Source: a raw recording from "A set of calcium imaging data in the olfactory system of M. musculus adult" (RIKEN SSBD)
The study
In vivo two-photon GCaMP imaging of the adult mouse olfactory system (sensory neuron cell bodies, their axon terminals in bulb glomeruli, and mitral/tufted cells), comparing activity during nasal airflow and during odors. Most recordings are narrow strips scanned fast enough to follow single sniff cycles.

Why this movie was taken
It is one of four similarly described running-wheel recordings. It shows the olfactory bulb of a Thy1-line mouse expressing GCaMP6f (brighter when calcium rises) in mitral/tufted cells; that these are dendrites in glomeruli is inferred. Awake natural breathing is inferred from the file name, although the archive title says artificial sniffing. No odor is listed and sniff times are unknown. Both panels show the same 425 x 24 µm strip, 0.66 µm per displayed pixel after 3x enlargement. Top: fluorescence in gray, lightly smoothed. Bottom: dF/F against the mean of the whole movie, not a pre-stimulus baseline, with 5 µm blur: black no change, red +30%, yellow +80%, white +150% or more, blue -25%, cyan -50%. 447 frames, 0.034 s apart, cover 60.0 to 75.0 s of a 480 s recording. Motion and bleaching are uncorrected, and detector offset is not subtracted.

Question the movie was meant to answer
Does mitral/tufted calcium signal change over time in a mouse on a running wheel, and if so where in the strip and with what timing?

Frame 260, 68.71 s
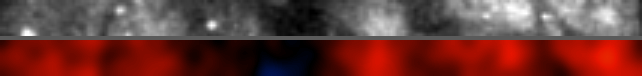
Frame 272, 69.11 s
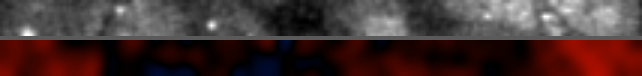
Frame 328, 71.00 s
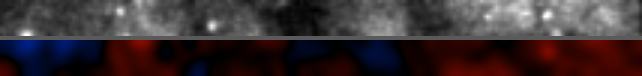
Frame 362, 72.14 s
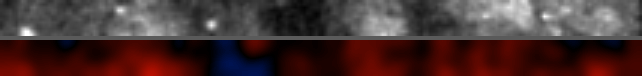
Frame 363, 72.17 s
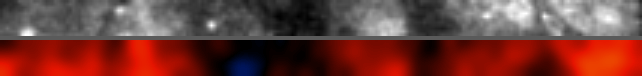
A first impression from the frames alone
The two ends of the strip stay active together after the intervening glomeruli have decayed. In three successive large events the glomerular territories at opposite ends keep raised mitral/tufted calcium while those between fall to or near their means. This shows at 68.98 to 69.11 s, more weakly around 70.0 to 70.26 s, and most clearly at 72.41 to 72.48 s. Activity spreading locally, or inhibition falling off with distance, would not simply join two ends a few hundred µm apart across quieter tufts. The ends may share receptor tuning, airflow sensitivity or long-latency input. The grouping is conditional, because at 65.55 s the farthest territory is raised and the outermost part is not. The main alternative is optical: if the imaging plane is curved or tilted relative to the glomerular layer, one axial displacement could affect both ends alike and the centre differently.

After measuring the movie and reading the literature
Two distant smell-map patches brighten and linger together
In 15 seconds from one awake mouse recording, two separated patches of the olfactory bulb stayed bright together, with the patches between them dimmer, in two of three large events, and rose and fell together more closely than any other non-neighbouring pair; the cause is untested.

First, what could not be tested. There is no z-stack, inert dye, breathing trace, odor list or full 480 s recording, so an axial shift is not strictly excluded and the cause is untested. The claim concerns one strip for 15 s.

In a mouse on a running wheel, the signal from mitral and tufted cells falls into blocks with sharp borders, as glomeruli would (inferred). Three large excitations, at about 68.7, 70 and 72.2 s, raise much of the strip.

The reader's claim, that the two end blocks stay bright together over faded intervening ones, holds in 2 of 3 events. Late in the third, A is at +61% and F +43%, the blocks between at +9 to +17%; late in the first, +30 and +20% against +3 to +7%. In the second, the intervening block B is as high as the ends. Nor is it simply longer activity: in the third event A, D and E all halve in about 0.17 s, so A mainly has further to fall; in the first, the ends do last longer.

A and F are also linked over the whole clip. After accounting for the four blocks between them their correlation is 0.56, the highest of 10 non-adjacent pairs (next 0.21) and positive in 8 of 8 time blocks. A simulation with one common signal gave a median of 0.21 and never exceeded 0.53 in 2000 runs. Outside the three events the value is 0.40, only at that simulation's 97.5% point, so the link is weaker evidence there. Another neighbouring pair, D and E, is tied more closely (0.69).

Movement was measured in four segments. Injected shifts were recovered, and removing the measured ones left 0.53. But the left end shows a fitted sideways shift of 0.25 to 0.41 µm in all three events, the punctum in A is too clipped to judge, and puncta in E and F brighten. Puncta near B and at the B/C border stay steady, and the A/B border stays sharp. In-plane motion is therefore an unlikely cause; axial motion remains a rival.

In 0 of 3 other recordings are the two ends coupled, which argues against a scan-edge fault; 1 of 3 shows a clear different non-adjacent pair.

The nearest paper opened shows sniff bursts raising signal across the whole bulb even in clean air (PMC3610170). Input duration differs between glomeruli (PMC8059884), and glomeruli of unlike sensitivity are interspersed (PMC9352350). Two territories with shared drive on a common sniff signal would thus be ordinary. What is left as new is this one pair. The likely source paper was not found, so whether it plots this is unknown.

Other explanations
1. Motion, chiefly an axial shift of a curved or tilted plane. About 12%, not excluded. Against: adding local shifts barely changes A-F (.56 to .53); injected 1-pixel shifts are recovered at .90-1.06; puncta near B and at the B/C border stay at .95-1.03 in all three events; sharp A/B edge. For: the left segment has a fitted x shift of .38-.62 px (.25-.41 µm) in all 3 events, correlated with A (.34), which may be real or caused by the pattern change; E shows -.4 px in y in events 2 and 3. The punctum in A drops to .88 in event 3 (z -3.5) but is clipped in 31% of pixels, so it is uninformative. Two puncta, in E and F, brighten in all 3 events; taken as active neuropil, but this is an assumption. None of these measures depth directly.

2. Common decay with larger gain at the ends. About 15% as sole cause. For: event 3 half-decays. Against: B falls to -.10 by frame 372 after .59; event 1; regressions and one-factor simulation.

3. Chance in a short clip. About 5%.

4. Scan-edge, detector or display fault. About 3%: 0 of 3 other movies show it; panels agree.

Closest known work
Nearest: PMC3610170 (opened). Same: awake mitral/tufted calcium imaging; sniff bursts raise signal across the whole bulb even in clean air; trial variation correlated across glomeruli. Differs: explains the strip-wide part; the passages read describe no specific distant pair lingering together. Left as new: one such pair in one clip.

PMC8059884 (opened). Same: glomerulus-specific latency and duration of input to mitral/tufted tufts, awake too. Differs: mainly odor-evoked glutamate.

PMC9352350 (opened). Same principle: glomeruli of different sensitivity are interspersed. Differs: odor-evoked sensory input.

PMC13116878 (opened). Same: glomerulus-specific basal activity in awake mice, dependent on airflow and cholinergic input. Differs: static map.

PMC7378796 and PMC6597857: abstracts only.

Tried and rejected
Count of both-ends frames: 27, against 0-7 for other pairs including an end and 17 for D-E; dropped because shifting F gives median 16, maximum 34. Strip-mean-subtracted correlations not used as proof, since subtraction distorts them. In a one-factor fit the A-F residual (+.11) is no larger than D-E (+.10) and near C-F (+.09), so A-F is not the only extra link. C-F partial is .26 outside events and B-F .21 with p .03. No clear delay between the ends: peak at 0-1 frame (.81, .84).

Could processing have produced it? The 5 µm blur and colour scale no: gray data show it and blocks lie ~300 µm apart between their inner edges. The whole-movie mean as baseline and unsubtracted offset can alter percentages and what counts as "near the mean", but not correlations; absolute changes agree. Clipping is confined mainly to puncta (0.03% of pixels). Excerpting 15 of 480 s and choosing three events could favour the pattern; not testable here.

